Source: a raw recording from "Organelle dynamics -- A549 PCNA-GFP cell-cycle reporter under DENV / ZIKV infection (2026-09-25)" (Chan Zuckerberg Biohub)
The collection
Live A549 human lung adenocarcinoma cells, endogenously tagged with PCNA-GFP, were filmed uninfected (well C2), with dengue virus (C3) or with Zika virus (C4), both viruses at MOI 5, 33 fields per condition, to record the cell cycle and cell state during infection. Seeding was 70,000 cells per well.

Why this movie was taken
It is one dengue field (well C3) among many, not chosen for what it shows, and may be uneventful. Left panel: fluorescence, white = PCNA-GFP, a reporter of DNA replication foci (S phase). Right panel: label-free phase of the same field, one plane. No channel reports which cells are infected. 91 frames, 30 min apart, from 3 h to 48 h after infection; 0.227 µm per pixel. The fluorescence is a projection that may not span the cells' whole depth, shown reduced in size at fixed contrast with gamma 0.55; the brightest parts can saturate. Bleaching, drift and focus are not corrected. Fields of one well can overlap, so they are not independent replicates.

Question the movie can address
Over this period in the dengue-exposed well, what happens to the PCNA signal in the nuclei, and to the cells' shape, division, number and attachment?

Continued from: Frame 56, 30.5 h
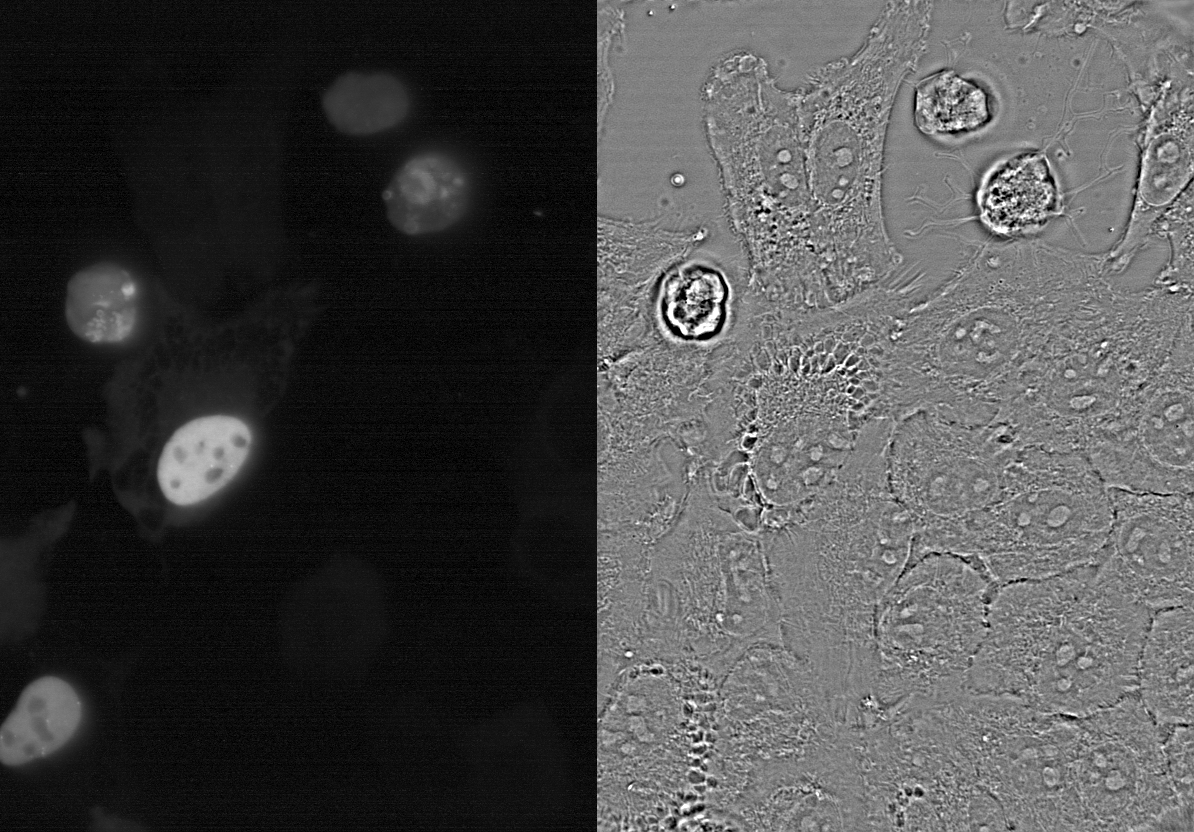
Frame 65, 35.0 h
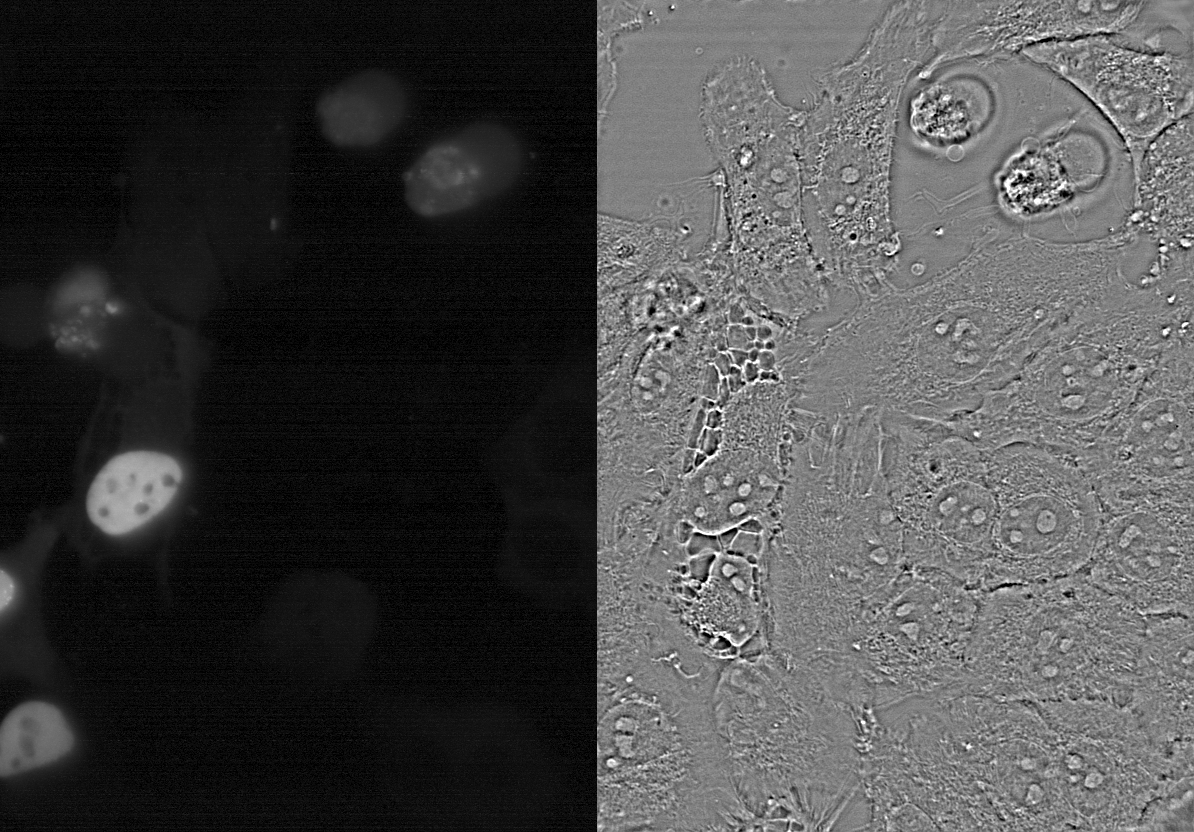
The central cell stays alive but stalled between S phase and mitosis: about 8 h after losing most of its foci, its PCNA is diffuse in an intact nucleus with clear nucleoli. Earlier labelled cells here needed only about 1–3 h, so a G2 delay or arrest is likely, perhaps from a DNA-damage checkpoint or stress. The lower edge nucleus, probably its sister, also remains diffuse and undivided about 4.5 h after its own foci dispersed. The central cell's PCNA-excluding vacuoles enlarge and pack together as it narrows. They could be swollen ER or endosomal compartments; phase cannot tell.

Vacuolation also reaches GFP-poor cells. Vacuoles appear along the border of the upper pair from about 32 h and largely clear by 35.0 h, while a cell below the central one becomes heavily vacuolated. This weakens my suggestion that GFP-poor cells are less susceptible.

The dead cells balloon from about 32–32.5 h. Diffuse PCNA spreads into smooth, clear swellings while its clumps stay behind, fitting secondary necrosis as the cortex fails. Another edge nucleus with bright foci is still replicating. Most of the monolayer stays attached.

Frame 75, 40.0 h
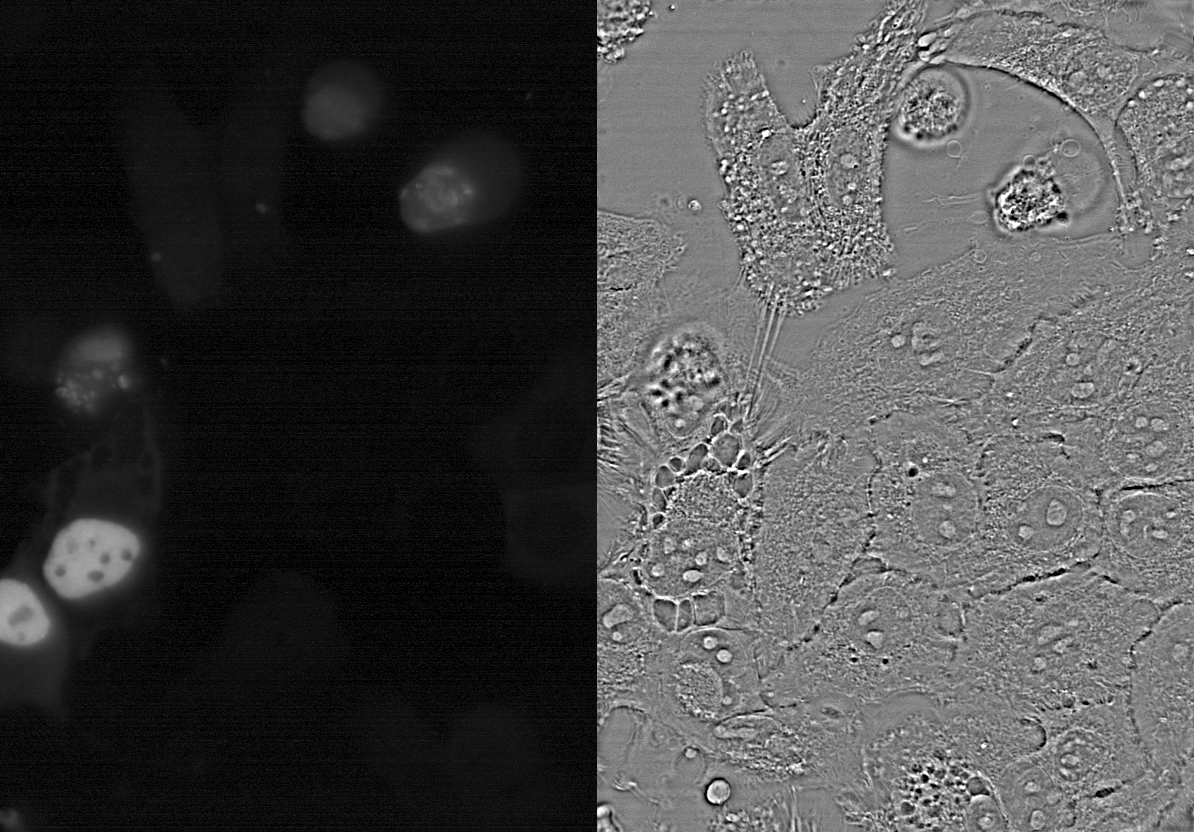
The central cell remains alive but has still not divided about 13 h after losing most of its replication foci, which strengthens the case for a G2 arrest over a short delay. Its PCNA stays diffuse in an intact nucleus with sharp nucleoli, while its vacuoles persist, with large, rounded ones at both ends by 40.0 h. The edge nucleus beside it, still carrying bright points at 37.5–39.0 h, becomes mostly diffuse by 40.0 h, so it is probably finishing S phase.

Mitosis is not blocked everywhere. A GFP-poor cell in the lower monolayer contracts on retraction fibres at 38.0 h, is two rounded daughters at 38.5 h, and both lie flat by 39.0 h.

Vacuolation does not always lead quickly to death: the GFP-poor cell below clears most of its vacuoles by about 37.5 h and stays attached, while another farther down becomes vacuolated. The upper GFP-poor pair turns granular and, by 40.0 h, pulls back its lower edge, leaving taut retraction fibres; this may be stress or simply migration. The lower edge nucleus becomes crescent-shaped beside a blebbing mass at 38.5 h, then leaves view without having divided, so its death is likely but unconfirmed. The ballooned dead cells remain in place, and most of the monolayer stays flat.

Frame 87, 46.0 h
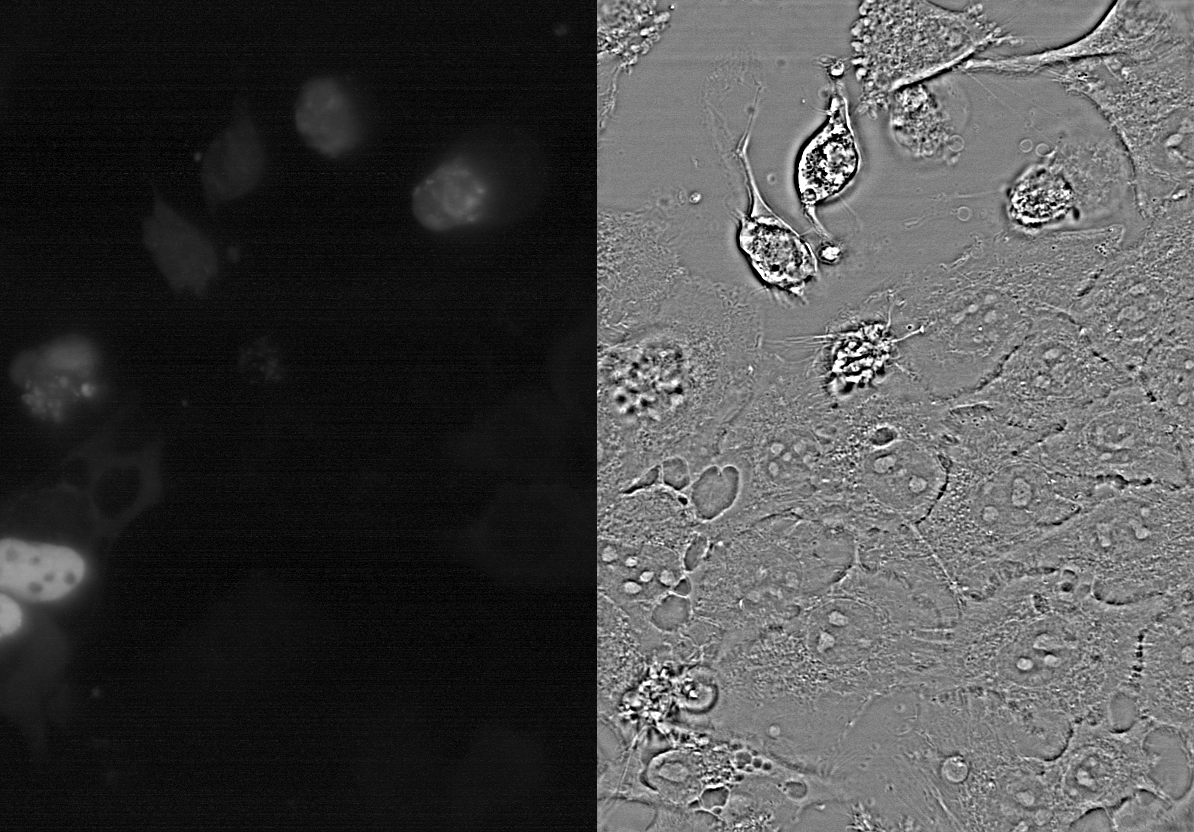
Death and division run side by side among the GFP-poor cells. One of the upper pair collapses into a blebbing body at 41.5 h and the other at 45.0 h, each within half an hour of being spread. They shrink into dense spindles on thin tethers instead of yielding daughters, so this is probably apoptosis; their vacuoles had cleared by 35 h, so clearance did not mean recovery. Another cell blebs below the central one at 43.5–44.0 h.

Yet three GFP-poor cells divide. One rounds on retraction fibres at 40.5 h, and two nuclei with fresh nucleoli lie in its place by 42.0 h. A second contracts around a plate-like band at 41.5 h and is two cells at 42.0 h. A third retracts at 43.5 h, its nucleoli gone, and is two rounded daughters at 44.0 h that flatten by 44.5 h. One daughter of the second division probably dies, blebbing at 44.5–45.0 h. Mitosis therefore still works in part of this dengue-exposed population; infection is unmarked.

The central cell survives with diffuse PCNA and an intact, elongating nucleus, still undivided about 19 h after losing most of its foci, which fits sustained G2 arrest. Its cytoplasm encloses fewer, larger vacuoles, probably through fusion.

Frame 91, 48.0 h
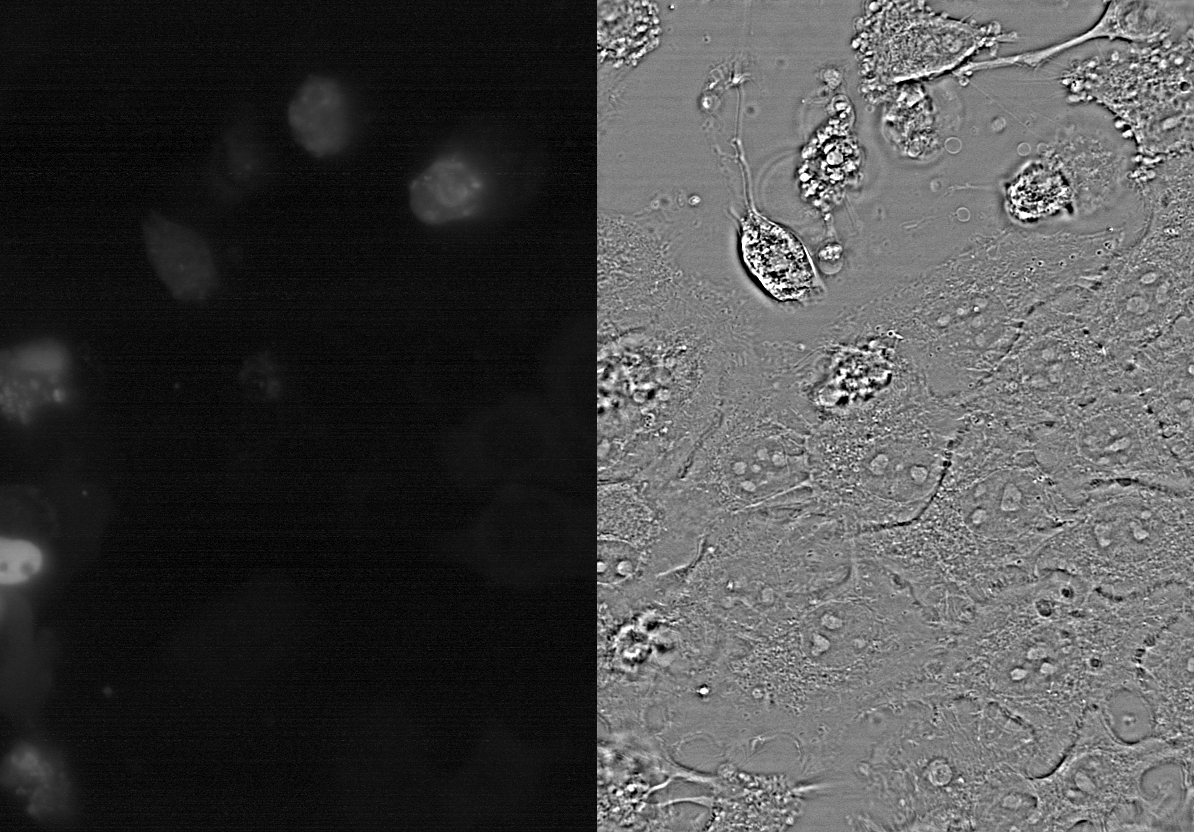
Dying cells now lose membrane integrity. Of the two GFP-poor cells that collapsed into spindles, the upper stays dense and faintly fluorescent through 47.0 h. By 47.5 h it is a loose granular remnant beside a clear swelling, and its faint signal has dimmed. Its membrane has probably ruptured and leaked soluble protein, fitting secondary necrosis after apoptosis. Its partner remains compact and keeps its signal.

Stress also reaches the upper monolayer, where a flat cell turns granular, blebs along its margin and pulls back by 48.0 h. A vacuolated cell at the lower edge contracts into granular material, probably dying.

The central cell shrinks its large vacuoles from 46.5 h and has almost none visible by 47.5 h. It moves partly out of view with diffuse PCNA, undivided about 21 h after losing most of its foci. Clearance does not prove recovery, since the upper pair died after theirs cleared. Dengue could explain this late decline, but this field alone cannot establish it; many neighbours remain flat.

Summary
PCNA, the sliding clamp that holds polymerases on DNA, gathers into foci at replication sites in S phase and disperses in G2. It floods the cell at mitosis, when the nuclear envelope breaks down, and is re-imported by the daughters. At first this cycle ran normally. Three labelled cells divided between 5.5 and 13.5 h, each rounding and re-spreading. Both daughters of the first division entered S phase only 3–5 h later. The central one replicated from about 9.5 to 27 h, then kept diffuse PCNA without dividing through 48 h; its probable sister replicated until about 30 h and was also undivided when it left view at 38.5 h, probably dying. A G1 daughter died at 22.5–23 h, two more labelled cells collapsed by 27 h and the daughter's sister by 27.5 h. PCNA-excluding vacuoles appeared in several cells from 22 h. GFP-poor cells divided until about 21 h and again between 38 and 44.5 h, while two others collapsed at 41.5 and 45 h. Dead cells swelled or ruptured, probably by secondary necrosis. Many cells stayed flat and attached.

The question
Partly. PCNA cycled through focal, diffuse and mitotic states early on (3–13.5 h). Later the surviving central nucleus held diffuse PCNA (27 h onward), while dying cells had dim, broken or clumped signal. Early cells spread and divided, so cell-free area fell from roughly half the field at 3 h to about a tenth by 20 h. No labelled division was seen after 13.5 h, but at least four GFP-poor cells divided at 38–44.5 h, so mitosis was not blocked throughout. Rounding and death then opened gaps in the upper monolayer, although several dead bodies stayed attached. Migration across the field edges prevents a reliable count. In three uninfected fields of this experiment labelled cells kept dividing through 44–48 h, and another dengue field also lost labelled cells by about 25 h. This fits dengue cytopathology, but few fields, one well per condition and no infection marker mean that cause is not shown.

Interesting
First, the central cell replicated for about 17.5 h, at or just beyond the 12.5–17 h of uninfected labelled cells, then spent about 21 h without mitosis, where uninfected cells needed roughly 2–5 h. Its probable sister stalled too. A G2 arrest is likely, its cause unknown; one uninfected labelled cell also held diffuse PCNA for over 35 h and died, so this state is not specific to dengue. Cyclin B1 and γH2AX staining and CHK1 or WEE1 inhibition would test checkpoint control.

Second, vacuoles cleared without ensuring survival: the lobed sister and the upper GFP-poor pair died later, while the central cell was still alive at 48 h. Vacuoles may mark ER or endosomal stress; clustered vacuoles also occur in uninfected cells, so the link to death is tentative. Live ER and endosome markers with dengue NS3 or dsRNA staining would relate them to infection.

Third, four labelled cells died by 27.5 h, while many GFP-poor cells stayed flat and some still divided. Labelled cells thrived under the same imaging when uninfected, so the tag or light alone is an unlikely cause; clonal susceptibility, infection level or chance remain. Infection staining in sorted GFP-high and GFP-low cells would separate these.

